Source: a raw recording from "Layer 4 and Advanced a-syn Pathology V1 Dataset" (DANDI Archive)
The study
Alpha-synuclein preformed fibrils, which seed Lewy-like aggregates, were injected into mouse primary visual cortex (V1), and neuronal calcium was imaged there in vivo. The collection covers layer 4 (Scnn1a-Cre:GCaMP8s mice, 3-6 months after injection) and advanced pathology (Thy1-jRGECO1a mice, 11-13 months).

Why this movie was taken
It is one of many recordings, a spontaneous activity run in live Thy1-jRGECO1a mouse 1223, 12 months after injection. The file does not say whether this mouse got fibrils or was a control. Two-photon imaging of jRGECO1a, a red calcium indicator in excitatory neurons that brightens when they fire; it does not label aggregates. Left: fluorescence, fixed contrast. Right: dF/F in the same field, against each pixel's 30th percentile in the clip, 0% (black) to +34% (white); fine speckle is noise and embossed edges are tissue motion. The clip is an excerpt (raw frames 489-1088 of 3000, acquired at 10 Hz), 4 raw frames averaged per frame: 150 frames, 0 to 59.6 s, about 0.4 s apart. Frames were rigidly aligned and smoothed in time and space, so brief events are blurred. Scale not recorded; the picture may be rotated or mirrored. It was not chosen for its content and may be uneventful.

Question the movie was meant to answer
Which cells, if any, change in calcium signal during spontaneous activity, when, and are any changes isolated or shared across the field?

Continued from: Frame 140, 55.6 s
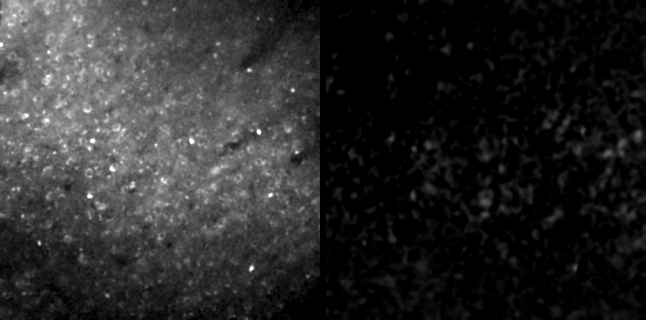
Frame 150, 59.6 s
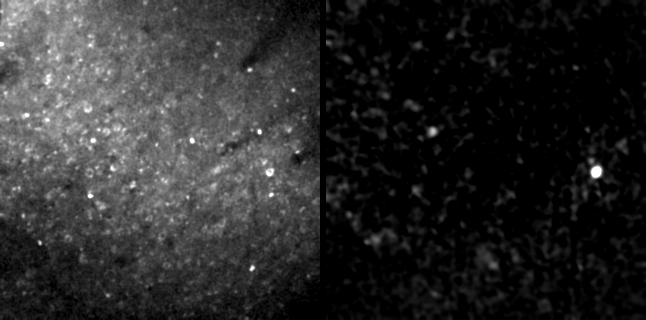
The circuit runs through two more weak population rises and ends with one neuron bursting strongly as the second subsides. Neuropil calcium is raised across most of the field at 56.4 and 56.8 s, when a central neuron stays strong, a vessel-side cell dims and another, nearer the centre, strengthens. By 57.6 s these are lost and the neuropil is near baseline, while a neuron at the dense-half edge remains raised, outlasting the shared drive.

Neuropil then lifts slightly, mostly on the side away from the vessels, by 58.4 s, with few active somata. Below the vessel streak, a neuron begins to fire at 58.8 s, during this lift, then nearly doubles its raw fluorescence at 59.2 to 59.6 s as the neuropil falls. Its ring-shaped soma now stands out, supporting real, probably sustained firing. A dense-half neuron brightens more weakly as neuropil falls.

Over the minute, activity is both shared and isolated: field-wide population rises recruit changing neurons, probably under common drive, while the strongest single-cell bursts can start before a rise, outlast it or fall in a lull. Focal shifts exaggerate some swings but explain only a minor part of most. Whether alpha-synuclein pathology shapes this cannot be judged here.

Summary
Excitatory V1 neurons admit calcium when they spike; jRGECO1a reports it, while neuropil pools calcium from many dendrites and axons. Without an imposed stimulus, this network alternated between population rises and lulls. Neuropil crested near 2.4, 5.2, 8.0, 10.8, 14.8, 16.4, 20.0, 23.6, 26.4, 28.0, 30.0, 32.0, 37.2, 40.0, 45.6, 47.6 and 56.4 s, with weaker later crests. Within each rise, neurons joined and left in sequence, most for a second or two, so common drive probably raised firing probability while each cell's inputs set its timing. Rises were largely field-wide with some local bias: the vessel side at 10.0 s, the dense half near 30.0 s. Lulls were deepest at 18.8, 27.2 and 36.0 s. Single neurons burst ahead of a rise (22.8 s), in a lull (38.8 s) or beyond a rise (28.8, 50.4 and 59.6 s). Local groups also fired together, at 31.6 and 38.0 s. Focus clearly worsened near 9.2 s and from 51 to 53 s, but persistently bright structures changed contrast only about a fifth as much as the neuropil overall, so focal shifts explain a minor part of most swings.

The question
Largely answered for this clip. Scattered neurons across the field change calcium, and their activity is both isolated and shared. Isolated firing is clearest at 22.8 s, before the neuropil lifts, and at 38.8 s, in a lull: one soma brightens by half or more in raw fluorescence, which a field-wide focal shift would not produce. The bursts at 28.8, 50.4 and 59.6 s also stand alone, but each began during a shared rise. Shared events are supported because neuropil in all parts of the field fluctuates together (correlations about 0.8 to 0.9), while focus changes little in most of them. At 31.6 s several neurons, including an adjacent vessel-side pair, join such a rise. Several doubtful spots over bright structures proved to be punctate or adjoining somata that brighten; a few remain uncertain. Spike timing is blurred, and unknown treatment prevents any conclusion about alpha-synuclein.

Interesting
1. Some neurons apparently join the population at one time and fire alone at another. One vessel-side cell bursts with its neighbour at 31.6 s and nearly alone at 59.6 s; an edge cell joins the rises at 7.6 and 28.0 s but bursts in a lull at 38.8 s. Population coupling may be flexible. I am moderately sure these are the same cells; tracking them through all 3000 frames against shuffled activity would test it.

2. Rises recur irregularly, typically about 2 to 4 s apart, possibly reflecting fluctuating arousal or cortical up-and-down states. Similar swings appear in another run of this mouse and in a second mouse, again with little change in the bright structures, so a purely optical cause is unlikely; in mouse V1, shared neuropil fluctuations depend on brain state (PMC5519560). Which state drives them is unknown. Pupil, locomotion and local field recordings, with a calcium-independent reference channel, would help.

3. Compact bright structures persist in every frame shown, some within or against somata that fire. They may be lysosomal indicator, as jRGECO1a puncta co-localise with LAMP-1 in V1 neurons (PMC4846379), or lipofuscin, perhaps reflecting age or proteostatic stress. Their persistence is certain, their identity here a guess. Spectral imaging, LAMP1 and phospho-synuclein staining, and uninjected age-matched controls would help.

